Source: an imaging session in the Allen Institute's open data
# When a running mouse stops to drink, nearly all the interneurons of its upper visual cortex turn down

This mouse performed a visual task at a run. It covered about 1.4 km in an hour, at a median speed of 46 cm/s, and it answered by braking hard and then licking. Running was its ordinary state, and its 553 stops were the events.

That habit exposed something about the inhibitory cells of its primary visual cortex (V1). When the mouse stopped for water, 94% of them lost activity together. Most largely recovered as soon as it ran again. One group did not: superficial cells that climb in the gaps between images stayed low for several more seconds, roughly the period in which no new reward could be earned. A second striking signal, a burst at each brake in a quarter of the cells, turned out to be mostly the brain shifting under the microscope.

## The circuit and the experiment

Cortical inhibition comes from several families of interneurons. Parvalbumin cells inhibit the cell bodies of excitatory neurons, and somatostatin cells inhibit their dendrites. VIP cells mainly inhibit other interneurons. Layer 1, just under the surface, holds further types, including neurogliaform cells, among axons arriving from the thalamus and other cortical areas.

Here all these families carried the calcium indicator jGCaMP8s, through the pan-inhibitory Slc32a1 driver. The recording covers 566 cell bodies in a four-month-old male, in eight planes from 38 to 294 µm deep, each sampled about 11 times a second. It compares interneurons across depth at the same moment, but it cannot name any cell's family. I call the 293 cells above 150 µm "upper" and the other 273 "deep".

The task was the Allen Institute's standard change detection, with the eight natural images used in training. An image flashed for 0.25 s every 0.75 s and repeated until another replaced it. A lick within about 0.75 s of the change earned water. Occasionally a repeat was omitted. Five minutes of grey screen came before and after the task, and a short film came last.

Fluorescence rose about 50 ms after image onset in all eight planes, so the stimulus and imaging clocks agree. Most sizes below are in SD, the standard deviation of a cell's own signal during the task, and ± gives a standard error. No pupil or eye measurements were available.

## Half of the mouse's misses were late answers

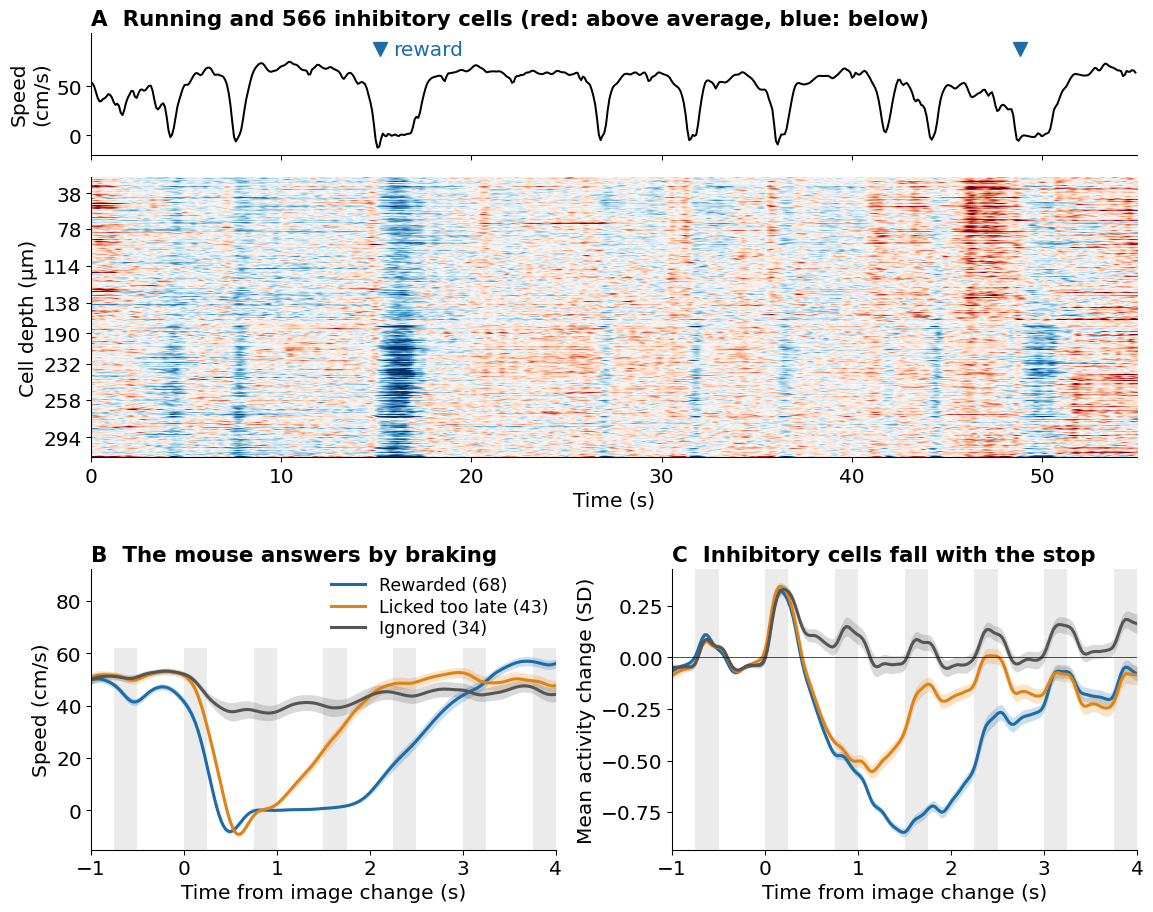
Panel A shows the mouse's style: long runs, brief checks, and a stop of about 1.8 s for each reward. Panels B and C show the changes that arrived while it was running, with grey bars marking the images. When already running, the mouse stopped after 79% of changes and 11% of ordinary repeats. An omission did not stop it (9%), but the image returning after an omission often did (37%).

Its score looks poor, with 82 hits on 180 changes. Yet on 47 of the 98 misses it licked just too late, at a median of 0.85 s, against about 0.55 s on hits. Only 51 changes were ignored. The hit rate fell from 79% in the first 35 minutes to 25% afterwards, but counting late answers it fell only from 90% to 60%. The mouse became slower as well as less responsive, perhaps as its thirst waned. The late answers are useful, because they contain a change, a brake and a lick without water.

The lick sensor also registered 2,161 contacts, about half of its total, while the mouse was sprinting at around 64 cm/s. These aborted 349 trials. They may be paw strikes rather than licks, and I have not counted them as answers.

## Stopping lowers activity in almost every interneuron

While the mouse drank, 531 of the 566 cells were significantly less active than just before the change. Nine were more active, eight of them in the two deepest planes. The average fall was 0.74 SD, and the median cell lost 12% of its baseline fluorescence. The population average fell on all 87 rewards, including five free ones. At time-shifted control moments, typically no cell fell.

Water was not required. Activity fell along nearly the same path after late, unrewarded answers, and recovered sooner as the mouse set off sooner (panel C). Even brief unrewarded stops, lasting a median of 0.37 s, lowered 518 cells, by a population average of 0.32 SD. Stops without licking and stops in front of a grey screen each gave roughly 0.2 SD. Glow from surrounding axons and dendrites also fell, but 454 cells still dropped during drinking when all of that glow was subtracted.

The population mainly distinguished moving from standing. Its mean level was −0.42 SD at rest, +0.06 at 30–40 cm/s and only +0.10 above 60 cm/s. At brief stops, both upper and deep cells were halfway down about 0.2–0.3 s after the wheel had lost half its speed. The larger fall during drinking took about half a second to get halfway. Tissue movement at the brake blurs any finer timing.

Other work shows that running raises activity in VIP, somatostatin and parvalbumin cells alike during visual stimulation (Pakan et al., 2016). A shared drive, from neuromodulators and from excitatory cells that are themselves boosted by running, is the likely source. This session shows how widely the effect is shared and that it can lapse within a fraction of a second. The fall need not mean that excitatory cells are released, since their own input may drop at the same time.

Reward itself excited almost nothing. In the first second of drinking, only about four cells rose above both their baseline and their level after unrewarded licks. This contrasts with the reward activation of most VIP cells reported across the cortex during early auditory learning (eLife, 2022, PMC9683790). In a trained mouse that halts for an expected drop, such a signal may be absent or buried under the loss of running drive.

## The apparent braking cells are mostly tissue movement

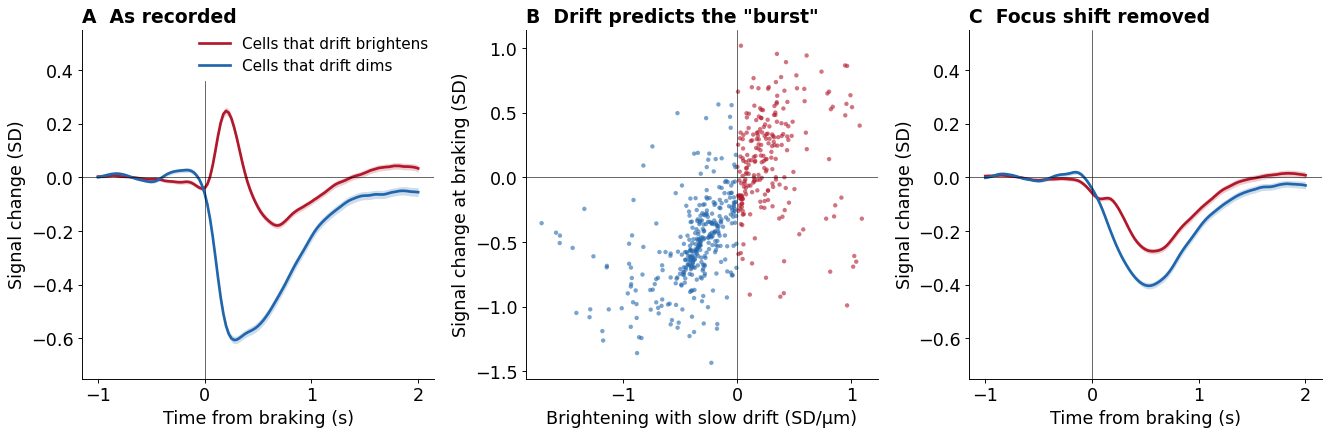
In the uncorrected recording, 140 cells brightened sharply at each brake, for about a quarter of a second. The pattern across cells was almost perfectly repeatable between alternate stops (correlation 0.99), and it appeared on a grey screen too. It looked like a class of interneurons that signals deceleration.

Geometry explains it better. Over the session the focal planes drifted by 3 to about 10 µm, so some cells slowly brightened as they came into focus while others dimmed. Of the 140 bursting cells, 125 were ones that drift brightened. Across all cells, the effect of slow drift predicted the effect of braking with a rank correlation of 0.73 (panel B). A jolt of roughly 1 µm along the optical axis would account for this.

With the estimated jolt removed, the number of cells rising by more than 0.2 SD dropped from 111 to 21, and both sets of cells showed a smooth dip (panel C). A few real braking cells may remain. The fall during drinking survives this test: even without correction, it appeared in 203 of the 228 cells that the movement should have brightened. Activity sizes elsewhere in this account have the jolt removed.

## Upper cells fill the gaps, and deeper cells follow the images

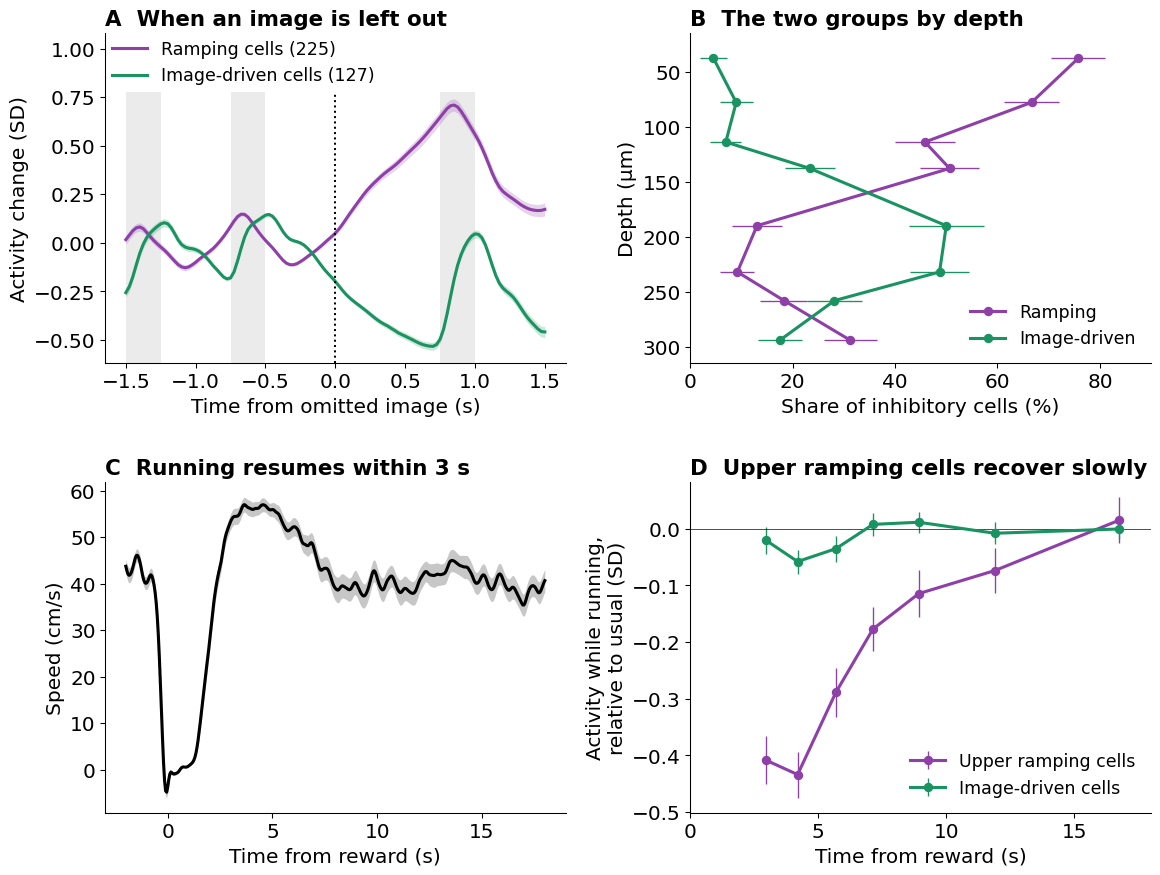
Omissions during steady running spread the cells along a continuum with two opposite ends (panel A). In 225 cells, or 40%, activity climbed through the blank and was cut back shortly after the next image arrived. These are the ramping cells, and images suppress them. In 127 cells, or 22%, activity sank until an image restored it. These are the image-driven cells. The remaining 38% lay in between. Each cell's behaviour was consistent between alternate omissions (correlation across cells 0.96), and running speed was nearly the same with and without the image.

Depth strongly predicted a cell's group (panel B). Ramping cells made up 76% of interneurons at 38 µm, 67% at 78 µm and about half at 114–138 µm. They fell to 9% at 232 µm, then returned to 31% at 294 µm. Image-driven cells made up 5% at the top and half at 190–232 µm. The profile held whether none or all of the surrounding glow was subtracted.

VIP cells are known to ramp between familiar images and through omissions (Garrett et al., 2020). But the two shallowest planes should lie in or at the border of layer 1, where most interneurons are not VIP cells. With two-thirds to three-quarters of the cells there ramping, other layer 1 types probably do it too. This is an inference from depth, and it depends on which cells the indicator revealed.

The ramp need not be a signal of surprise. It began about 0.3 s before every image was due, and an omission let it continue, with only modest steepening. Cells that rose most in ordinary gaps rose most in omissions (correlation 0.76). When the images ended for good, 88% of ramping cells ran above their late-task level, and 86% were still above it after three to five minutes. Electrical recordings in this task likewise show visual cortical ramps running uninterrupted through omissions (Science Advances, 2025, PMC12094227).

The simplest mechanism is that each image recruits inhibition onto the ramping cells, perhaps from the image-driven group, and they recover as it fades. One result does not fit neatly. On the grey screen before the task, only 56% of ramping cells exceeded their early-task level, so a blank screen alone does not fix their activity.

## After a reward, upper ramping cells stay low

Within 3 s of a reward the mouse was running again, faster than before (panel C above). Image-driven cells were by then back at their usual running level. The 174 upper ramping cells were not (panel D). Allowing for speed, image and time in the session, they were 0.43 ± 0.04 SD below their usual level at 4 s. They were still 0.18 below at 7 s, and had recovered by about 15 s. Sprint contacts with the lick sensor were common in this period, but the lull was nearly as deep without them.

The effect was widespread in this group and much weaker elsewhere, although about 100 other cells also dipped. Between about 4 and 5 s after a rewarded change, 145 of the 174 were significantly below their pre-change level, by a group average of 0.47 SD. The 33 image-driven cells in the same planes were 0.20 SD above theirs, which argues against a general dimming of the surface. Deep ramping cells were down by less than 0.1 SD. The ramping cells may therefore include more than one kind.

A new image alone did not cause the lull, since ignored changes during running left no trace (+0.01 SD). Neither did brief stops (+0.01), and unrewarded stops of about a second left little (−0.08 ± 0.07). Late answers to real changes gave an intermediate −0.21 ± 0.07. Completing an answer may thus contribute, with drinking or the longer stop adding to it. Only nine unrewarded stops lasted about as long as a drink, too few to separate the two.

The timing roughly matches the task. The next change never came sooner than 6.8 s after a reward, and the mouse behaved accordingly. It stopped for only 2% of repeats at 3.5–5 s after a reward, but for 16% at 6.5–8 s. My guess is that upper ramping cells receive a signal of alertness or expectation, separate from locomotion, that relaxes when nothing can be gained. Acetylcholine is one candidate, because interneuron types with more axon in layer 1 are more active in arousal, and state preference tracks cholinergic receptor expression (Bugeon et al., 2022).

These cells were, however, a poor guide to individual false stops. Such stops followed 6% of repeats when their activity was in its lowest quarter and 16% in its highest. Once recent running, the image and elapsed time were allowed for, that gap shrank to about three percentage points. They track the mouse's state while revealing little more about its next move than its behaviour already does.

## Interneurons register the changes that the mouse ignores

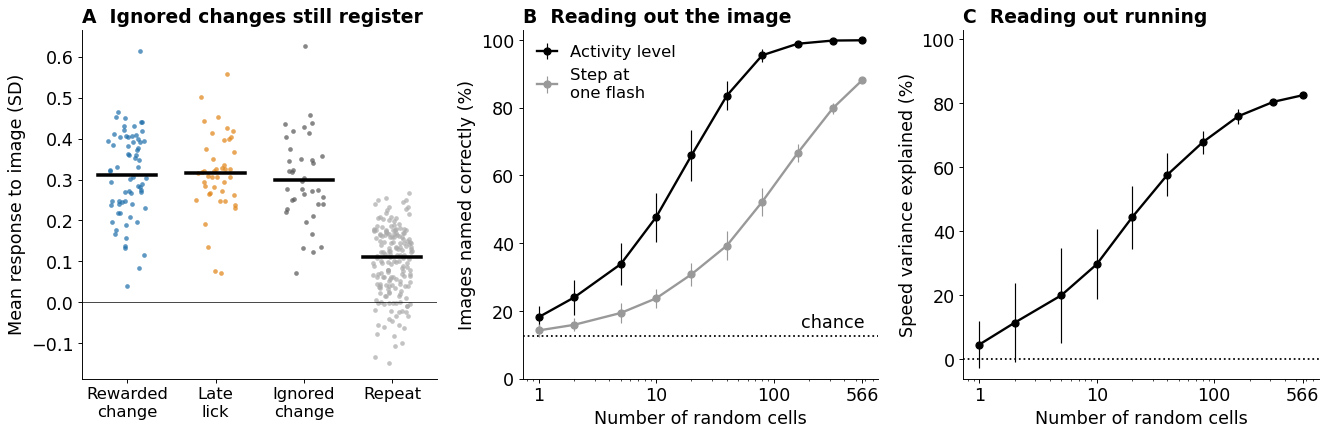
In the first quarter second, a changed image raised the population by 0.30 SD, about three times the response to the same image when repeated. Three-quarters of the cells (423) responded more to changes, and nine responded less. The surrounding glow shares this signal, and with all of it subtracted about 240 cells still responded more. Ramping cells shared in this brief excitation. The enhancement was gone by the next flash. Release from image-specific adaptation in the excitatory inputs is the likely cause.

The response was about 0.3 SD whether the mouse went on to earn water, lick late or ignore the change (panel A, one dot per presentation, with repeats thinned). Allowing for image and time in the session, ignored and answered changes differed by 0.01 ± 0.02 SD. On held-out trials, the population pattern separated changes from repeats with a score of 0.99, where 0.5 is chance and 1 is perfect. It did so equally for ignored changes. Ordinary repeats that provoked a false stop looked no more like changes than other repeats did (0.50).

So neither kind of error shows up as a mistaken early change signal in these interneurons. The errors may arise further on, where the signal is turned into action, although excitatory cells and later activity could tell a different story. What the mouse saw still mattered: 35 of the 51 ignored changes were to just three of the eight images.

## A few dozen interneurons carry both the image and the running

Each image, as it repeated, held the interneurons in its own pattern of activity. Nearly all cells (534) distinguished among the images, and image identity explained 13% of the variance in the median cell's level from flash to flash. A linear readout of those levels, tested on held-out stretches of the session, named the image 48% of the time from 10 random cells. It reached 84% from 40 cells and 99% from 160, against a chance level of 12.5% (panel B, black; bars show the spread across random sets of cells). Subtracting all the surrounding glow changed this little.

The pattern outlasted the flash. At the end of the grey gap, 40 cells still named the image 78% of the time. On the first flash after a change, the whole population usually still pointed to the old image, and by the second it pointed to the new one 81% of the time. Slow calcium decay probably supplies much of this persistence, so it need not be a memory held in firing. The step that a single repeat added to the standing pattern was much less informative, giving 40% from 40 cells and 88% from all 566 (grey).

The information was unevenly spread. The levels of the 20 most selective cells gave 97%. Twenty image-driven cells gave 81%, whereas twenty ramping cells gave 56%. Trained during running, the readout from all cells still named 84% of images when the mouse stood still, so much of the pattern survives the general fall. Ramping cells also followed the closing film: 92% did so reliably across repeats, as did 93% of all cells.

Running could be read from similar numbers. Twenty random cells explained 44% of the variance in speed, 160 explained 76% and the whole population 83% (panel C), though leftover tissue movement may help here. Twenty cells told running from standing 88% of the time, and one image from another 89% of the time. Many interneurons are thought to pool differently tuned excitatory neighbours, which should blur their preferences. Natural images probably differ enough in how they drive each small patch of cortex for those differences to survive the pooling.

## What this session adds

In this mouse, inhibitory activity varied on three time scales. Images pushed ramping and image-driven cells in opposite directions with every flash. Stopping lowered nearly all of them within a second. Rewards left the upper ramping cells low for several seconds after running had resumed.

The last result is the least expected and the least secure in its meaning. It comes from one animal on one day, and without the pupil or more long unrewarded stops it cannot be assigned to reward, expectation, general arousal or the pause itself. It does suggest that two moments with the same running speed can have quite different inhibition at the top of the cortex, depending on how recently the mouse stopped to drink.

